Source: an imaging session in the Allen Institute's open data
# Held down by pictures, lifted by waiting: VIP interneurons in the visual cortex of a mouse that quit but kept running

VIP interneurons are known as the cells that switch on when a mouse runs. This mouse ran for 96% of an hour-long visual task, yet its VIP cells were quiet for most of that hour. With the mouse almost never at rest, their other influences stand out. Each familiar picture held the cells at its own level, and the pattern shifted across the cortical surface. Their activity climbed for seconds while the mouse waited to lick, and collapsed when it drank. Their typical ramp when an expected picture fails to appear was barely present at first and emerged within twenty minutes.

The mouse also supplied a rough control. After 26 minutes it stopped working, while it went on running just as fast on average in front of the same pictures. The effects of the pictures survived. The climb during waiting did not.

## The circuit and the experiment

VIP cells, named for the vasoactive intestinal peptide they make, are inhibitory neurons that mainly inhibit other inhibitory neurons, especially somatostatin cells. Somatostatin cells inhibit the excitatory pyramidal cells, so VIP activity tends to loosen the brake on the cortex. Somatostatin cells also inhibit VIP cells in return. Other work has shown that running recruits VIP cells (Fu et al., 2014), and that they favour weak visual input and are suppressed by high contrast (Millman et al., 2020, eLife).

Here 21 VIP cells were imaged 175 µm deep, in layer 2/3 of primary visual cortex, in one adult male mouse. Activity is given as the percentage rise of a calcium indicator's fluorescence above each cell's quiet level during the task (ΔF/F), averaged over cells unless stated. That level includes much background signal, so the percentages understate the true changes. It fell over the hour in eight cells and rose in several others, probably as the focus drifted. A little screen light reached the detector. It confirmed the stimulus timing to within one imaging frame and was subtracted for the flashed pictures, whose effects were measured in the grey gaps between flashes.

One of eight natural pictures flashed for a quarter of a second every 0.75 s. It repeated several times and then changed, and a lick after the change earned water. Licking early postponed the change. The mouse had seen these pictures in 47 earlier sessions, but this was the first session in which flashes were sometimes left out, 203 in all. Five minutes of grey screen came before and after the task, and a short repeated film came last.

While working, the mouse caught 72 of 97 changes. It also guessed often, and began a new bout of licking about every six seconds. After quitting it caught 1 of 197. Its mean speed was 36 cm/s before quitting and 37 cm/s after.

## 1. Familiar pictures keep the cells far below their grey-screen level

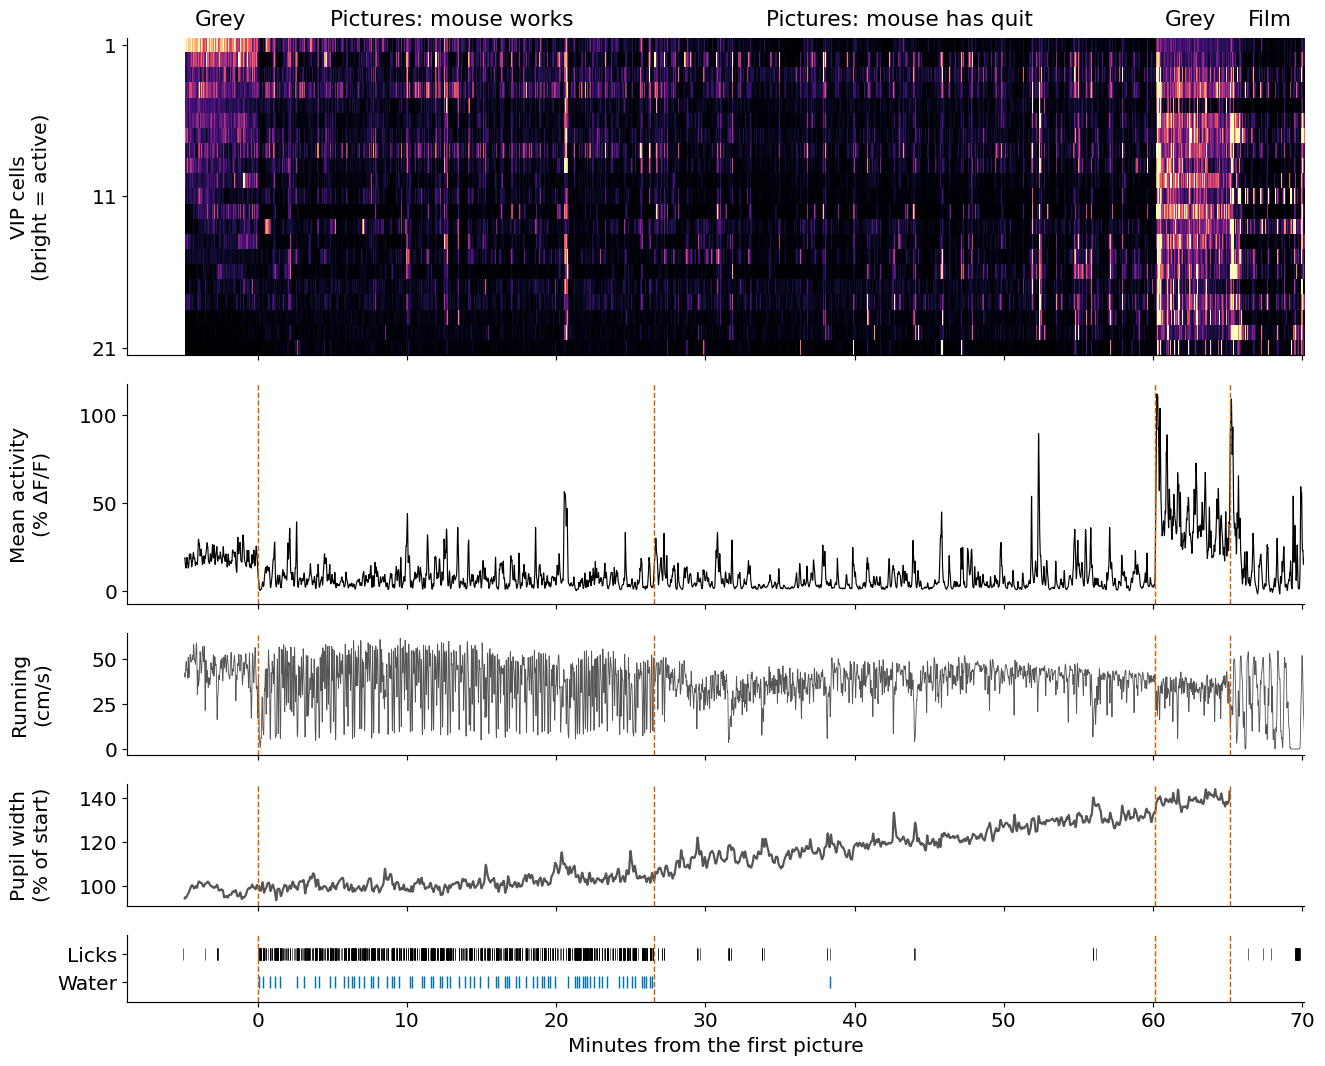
The overview shows each cell, scaled to its own range, above the population mean and the behaviour. Activity averaged 19% on the opening grey screen, 8% while the mouse worked, 7% after it quit and 41% on the closing grey screen. All 21 cells were more active on that closing screen than in the last five minutes of pictures. The contrast held at matched running speeds, and after subtracting all the glow of the surrounding tissue.

It was less general at the start. Only 14 cells were more active on the opening screen than in the first five minutes of pictures, and three supplied over half of the opening signal. The doubling between the two grey screens may owe something to focus, since it was nearly absent in the eight cells that dimmed.

The restraint was renewed flash by flash. After the first ten minutes, 16 cells crept upward during each grey gap and 13 dipped significantly after the next picture. None showed a significant rise to the repeated pictures taken together, although four had done so in those first minutes. This sawtooth is the established behaviour of VIP cells facing familiar images, whereas novel images drive them (Garrett et al., 2020, eLife).

The probable mechanism is that each picture recruits somatostatin cells, which inhibit the VIP cells. Half a second of grey allows only the start of a recovery. Somatostatin cells were not recorded, so their role is an inference here and in what follows.

## 2. Each picture sets its own level, over several repeats

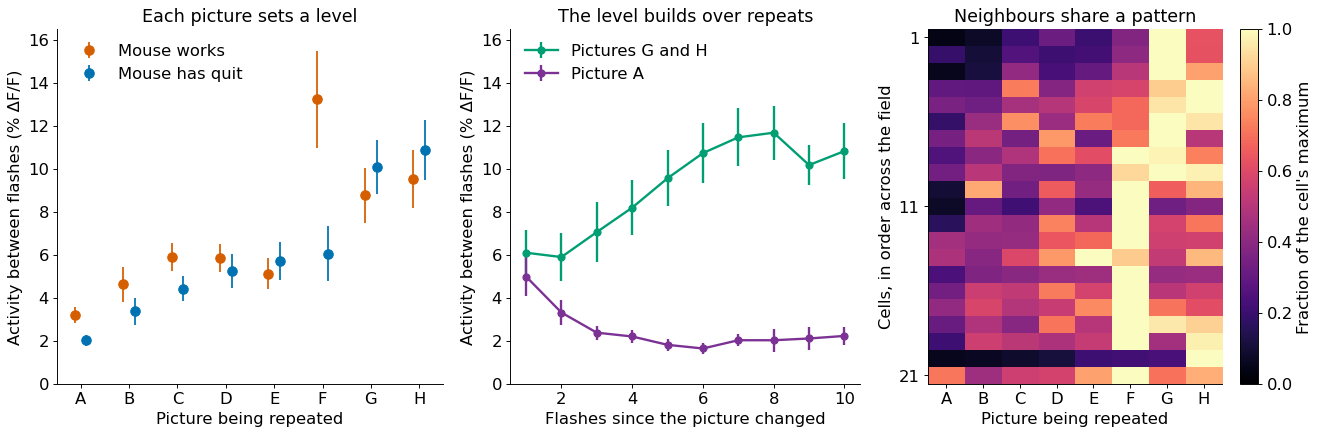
The pictures, lettered A to H in order of the activity they allowed, were far from interchangeable. From the fourth repeat onward, activity between flashes averaged 2.4% under picture A and 10.9% under picture H (left panel; error bars throughout are standard errors). The screen was the same grey at all those moments, so the cells carried a trace of what had just been shown. Twenty of the 21 cells distinguished the pictures, and 14 were at their quietest under A.

Picture identity explained 28% of the variation among 298 runs of repeats, against at most 7% when the labels were shifted in time. Running speed, pupil size, gaze, brain movement and elapsed time together explained 4%, and allowing for them left the picture effect intact. The ranking also largely outlasted the mouse's interest. The three pictures that allowed most activity during work gave 9.1% after quitting, and the three that allowed least gave 3.7%. Picture F was an exception, falling from 13% to 6%.

Suppression came faster than release (middle panel, after quitting). Picture A had the cells near their floor by its third flash. Under G and H, activity rose from 6.4% after the second and third flashes to 11.6% after the sixth to ninth, a build-up of about five seconds. Firing inferred from the calcium signal rose too, so this was not merely the indicator accumulating.

The permissive pictures also opened the door to collective bursts. On 58 occasions the population mean leapt above 25%, typically with about half the cells joining in. Of those bursts, 46 came under F, G or H, which made up only 38% of the flashes. About half of all bursts followed a missing flash, but the rest favoured the same pictures.

A plausible explanation is that some pictures drive local inhibition strongly and others weakly. Under a weak one, the somatostatin response fades with repetition, and mutual inhibition then tips the balance toward the VIP cells. This fits a report that during sustained stimulation most somatostatin responses weaken while VIP responses grow (Heintz et al., 2022, Nature Communications).

## 3. The most permissive picture changes across the cortex

The cells broadly agreed on the most suppressive pictures, but differed on the most permissive, and they differed by place (right panel above). The seven cells nearest one side of the field were all more active under G than under F. Of the other 14, 12 were more active under F. The balance between the two pictures tracked position across the field with a rank correlation of 0.7. This gradient was clear after quitting but weak during work, when F was the most permissive picture for 16 cells.

That pair was picked by eye, but the result holds for all eight pictures together, both during work and afterwards. With each cell's profile measured on separate runs, the closest quarter of cell pairs correlated at 0.59 and the most distant quarter at 0.36. Shuffling the cells' positions almost never produced so strong a dependence on distance (p < 0.001). It survived full subtraction of the surrounding glow, and it remained, though weaker, when large bursts were given less weight.

Visual cortex holds a map of the visual field, so the two sides of the imaged patch look at somewhat different parts of each picture. The simplest guess is that VIP cells escape wherever their part of the scene is bland. If so, they would loosen inhibition locally, where the input is weak. Neither receptive fields nor the pictures themselves were available to test this.

## 4. Activity climbs while the mouse waits to lick

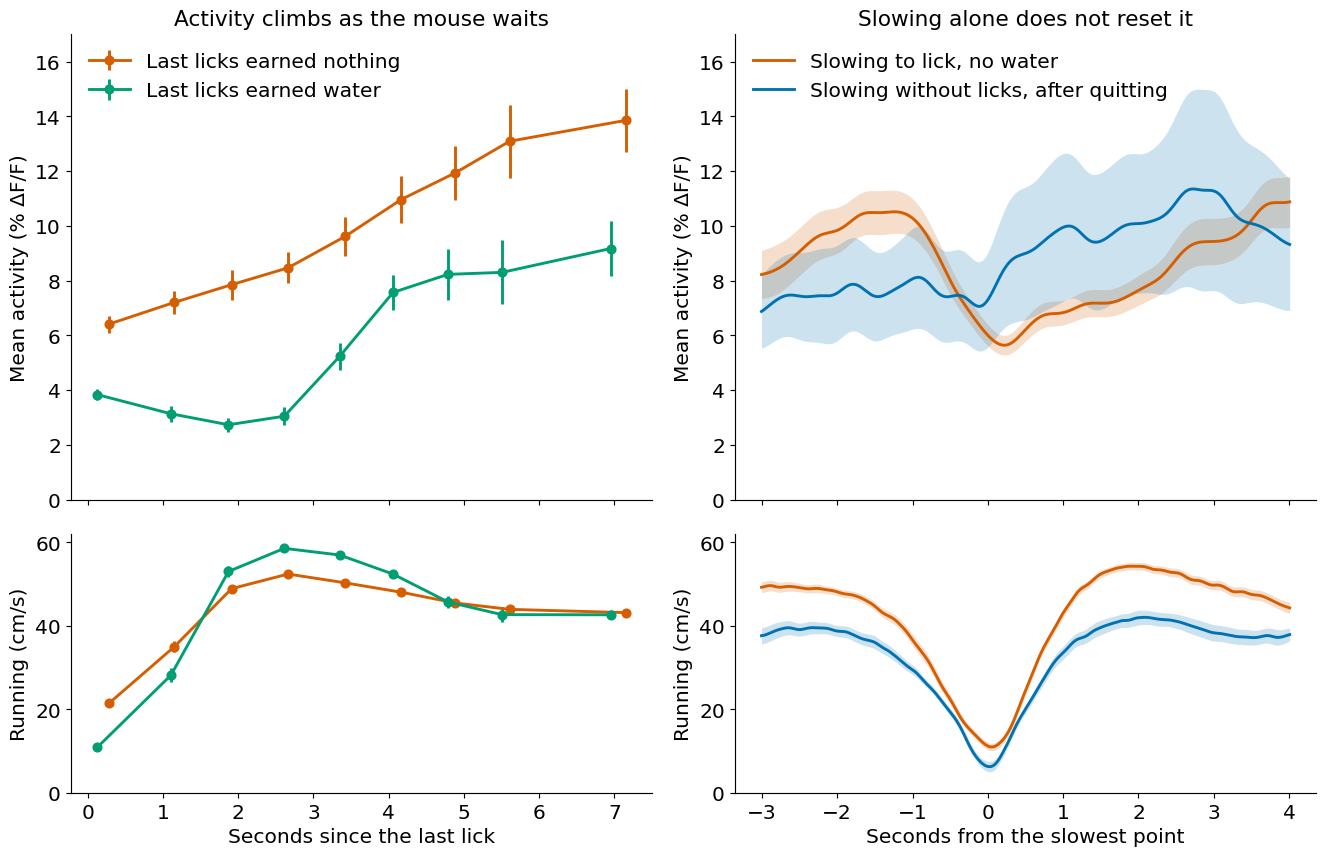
While working, the mouse repeated a cycle: it slowed, licked, sprinted off and waited. The VIP cells followed that cycle, but lagged far behind the legs (left panels). Between 1.5 and 3 s after the last lick, the mouse was at its fastest, 52 cm/s, and activity was 6.6%. At 6 to 9 s it had eased to 43 cm/s, and activity had doubled to 13.1%. Over the same interval, its chance of licking at an unchanged picture rose from 4% to 23%.

With speed, pupil, picture, recent reward and time in the session allowed for, activity rose by 1.2 percentage points per second of waiting (95% interval 0.7 to 1.8). Thirteen cells climbed significantly and none declined. Licking does shift the brain slightly. Allowing also for sideways brain movement and for gaze reduced the slope to 0.9, with six cells still individually significant. Allowing instead for the previous few seconds of running also gave 0.9, so a delayed effect of the sprint may contribute.

The climb was not just the build-up over repeats described above. It restarted after fruitless licks, even when the same picture had already been shown eight times or more. The two influences did interact: the climb was about three times steeper under the three permissive pictures than under the three most suppressive.

Nor was braking enough to reset it (right panels). In 93 slowdowns with unrewarded licking, activity fell from 10.4% to 6.2%. The fall was largest in the cells that dimmed over the hour, so some of it may be a brief shift of focus. In 33 similarly deep slowdowns without licking, after the mouse had quit, activity did not fall. No climb followed slowdowns in that later period either; the slope was −0.1 points per second. Nor did one follow the 19 stray bouts of licking after quitting.

It is tempting to call this a decision signal, but the data do not support that. At a given waiting time, activity did not tell whether the mouse would lick at the next flash, scoring 0.54 on a scale where 0.5 is chance and 1 is perfect. Activity before caught and missed changes did not differ reliably either. The cells tracked how long the mouse had waited, without revealing its next move. One guess is that frontal or cholinergic input grows with the expectation of a change. Slow recovery from an inhibition triggered by licking would look much the same.

## 5. Drinking nearly silences the cells

The deepest point of the cycle followed success. Activity fell from 10.9% just before a caught change to 2.6% around two to three seconds later, as the mouse drank. Seventeen cells fell significantly and only one rose, slightly. Inferred firing all but stopped.

The change of picture contributed little to this fall. After quitting, a change lowered the population by less than one point. The quiet also outlasted the drinking. Between 1.5 and 3 s after the last lick, activity was 2.9% if the licks had earned water and 8.2% if they had not. The mouse was by then sprinting in both cases, at 56 and 51 cm/s. But it had paused for about 3.7 s to drink, against 0.8 s for a fruitless lick, and allowing for its recent running removed about three-quarters of the difference. The water cannot be separated here from the longer licking and longer pause that came with it.

Whatever its cause, the fall runs against a prominent result. In mice learning an auditory task, reward activates most VIP cells across the cortex, including visual cortex (Szadai et al., 2022, eLife). The difference may lie in training. For this practised mouse, water was no news, and may simply have ended a period of expectation.

## 6. The response to a missing picture emerges within twenty minutes

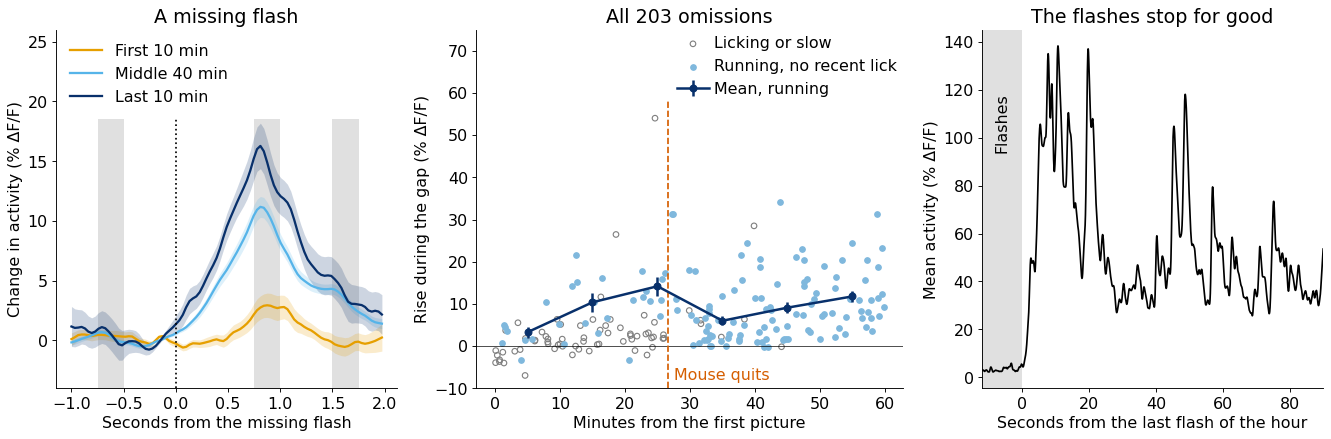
When a flash was left out, the cells ramped upward, by 7 points on average. Twenty of the 21 took part, or 17 once all the surrounding glow was subtracted. The ramp continued until the next picture arrived (grey bars), and turned down within a tenth of a second of it. Cells reached half their rise between 0.26 and 0.61 s after the flash was due, with a median of 0.39 s. Their order was only loosely repeatable between halves of the trials (correlation about 0.4). They rose together far more than in sequence.

A simple surprise signal should be largest the first time a rule is broken. These cells did the opposite. The 33 omissions of the first ten minutes, the first this mouse had ever met, raised activity during the gap by only 0.9 points, indistinguishable from ordinary flashes. The rise was 5.6 points in the next ten minutes and 11.5 in the last ten. It grew significantly in 15 cells and shrank significantly in none. Drifting focus is an unlikely cause, since the growth was as large in the eight cells that dimmed.

Part of that growth reflects what the mouse was doing (middle panel). Between the tenth minute and quitting, omissions gave about 11 points when it was running with no recent lick, but only 4 when it was licking or slow. Counting only the running kind, the nine omissions of the first ten minutes gave 3.3 points. The nine of the next ten minutes already gave 10.4, and there was no reliable upward trend thereafter. The response also outlasted the work. Across all omissions it was 7.3 points in the ten minutes before quitting and 6.9 in the ten minutes after, though the running kind hint at a temporary sag, from 11 to 7.

Did the circuit learn about omissions? Two observations fit a plainer account, in which an omission just allows more time to recover from the last picture. First, the response depended on that picture: 3.5 points after A, and about 10 after F, G or H. Second, the sawtooth around ordinary flashes was also missing in the first ten minutes, so the change was not confined to omissions. Electrical recordings in this task likewise show visual cortical firing ramping straight through an omission, with no break at the expected time (Nitzan and Buzsáki, 2025, Science Advances). None of this rules out a learned expectation, and one session cannot tell whether the slow start happens every day or only on first meeting omissions.

Omissions revealed only a small part of the cells' range. When the flashes ended for good, activity climbed from 3% to about 100% within five seconds, then settled near 40% (right panel, a single event). The mouse braked as it climbed, so the overshoot could be a rebound from inhibition or a reaction to the unexpected ending.

## 7. Pupil-linked arousal explains little

Quitting did not look like drowsiness. The pupil widened steadily afterwards, ending the task 31% wider than it began, while mean VIP activity stayed about level. Between the first and second ten minutes, when the omission response emerged, the pupil widened by only 1%.

From second to second, the cells followed one another much more closely than they followed the pupil. During the task, the typical pair of cells correlated at 0.4. The population correlated with pupil width at 0.13 during work and 0.07 afterwards. Its correlation with running speed was 0.20 during work, or 0.3 allowing the cells a lag of a second or two, and near zero afterwards. About 200 rapid eye movements produced no detectable change. These weak links probably reflect a mouse that was always aroused, leaving visual inhibition to govern when its VIP cells could fire. They say little about the step from rest to running, which this animal seldom took.

Quiet did not mean unresponsive. Several cells that looked almost silent during the task came alive on the closing grey screen, although cells that never fired would have gone undetected.

The film showed that visual input does not always suppress these cells. Activity averaged about 60% during the first 30-second viewing, above the preceding grey screen. It sank to 10% or less for the third to eighth viewings and partly recovered in the last two. One cell fired near the opening of the clip on nearly every pass. A fading response to a new kind of scene is a reasonable guess, but the mouse also started and stopped running in time with the film, so vision and behaviour are entangled here.

## What this suggests about the circuit

In this one mouse, VIP cells behaved as though a steady push were working against a visual brake. The brake depended on which picture had just appeared and on where a cell sat in the cortex, and it operated whether or not the mouse was working. A second influence, present during work, raised activity through each wait and withdrew it after licking, above all after a pause to drink. If these cells disinhibit their neighbours as they do in other experiments, this patch of cortex would be most receptive after a long wait under a permissive picture, and least receptive just after a reward. That consequence remains a prediction, because the pyramidal cells were not recorded.

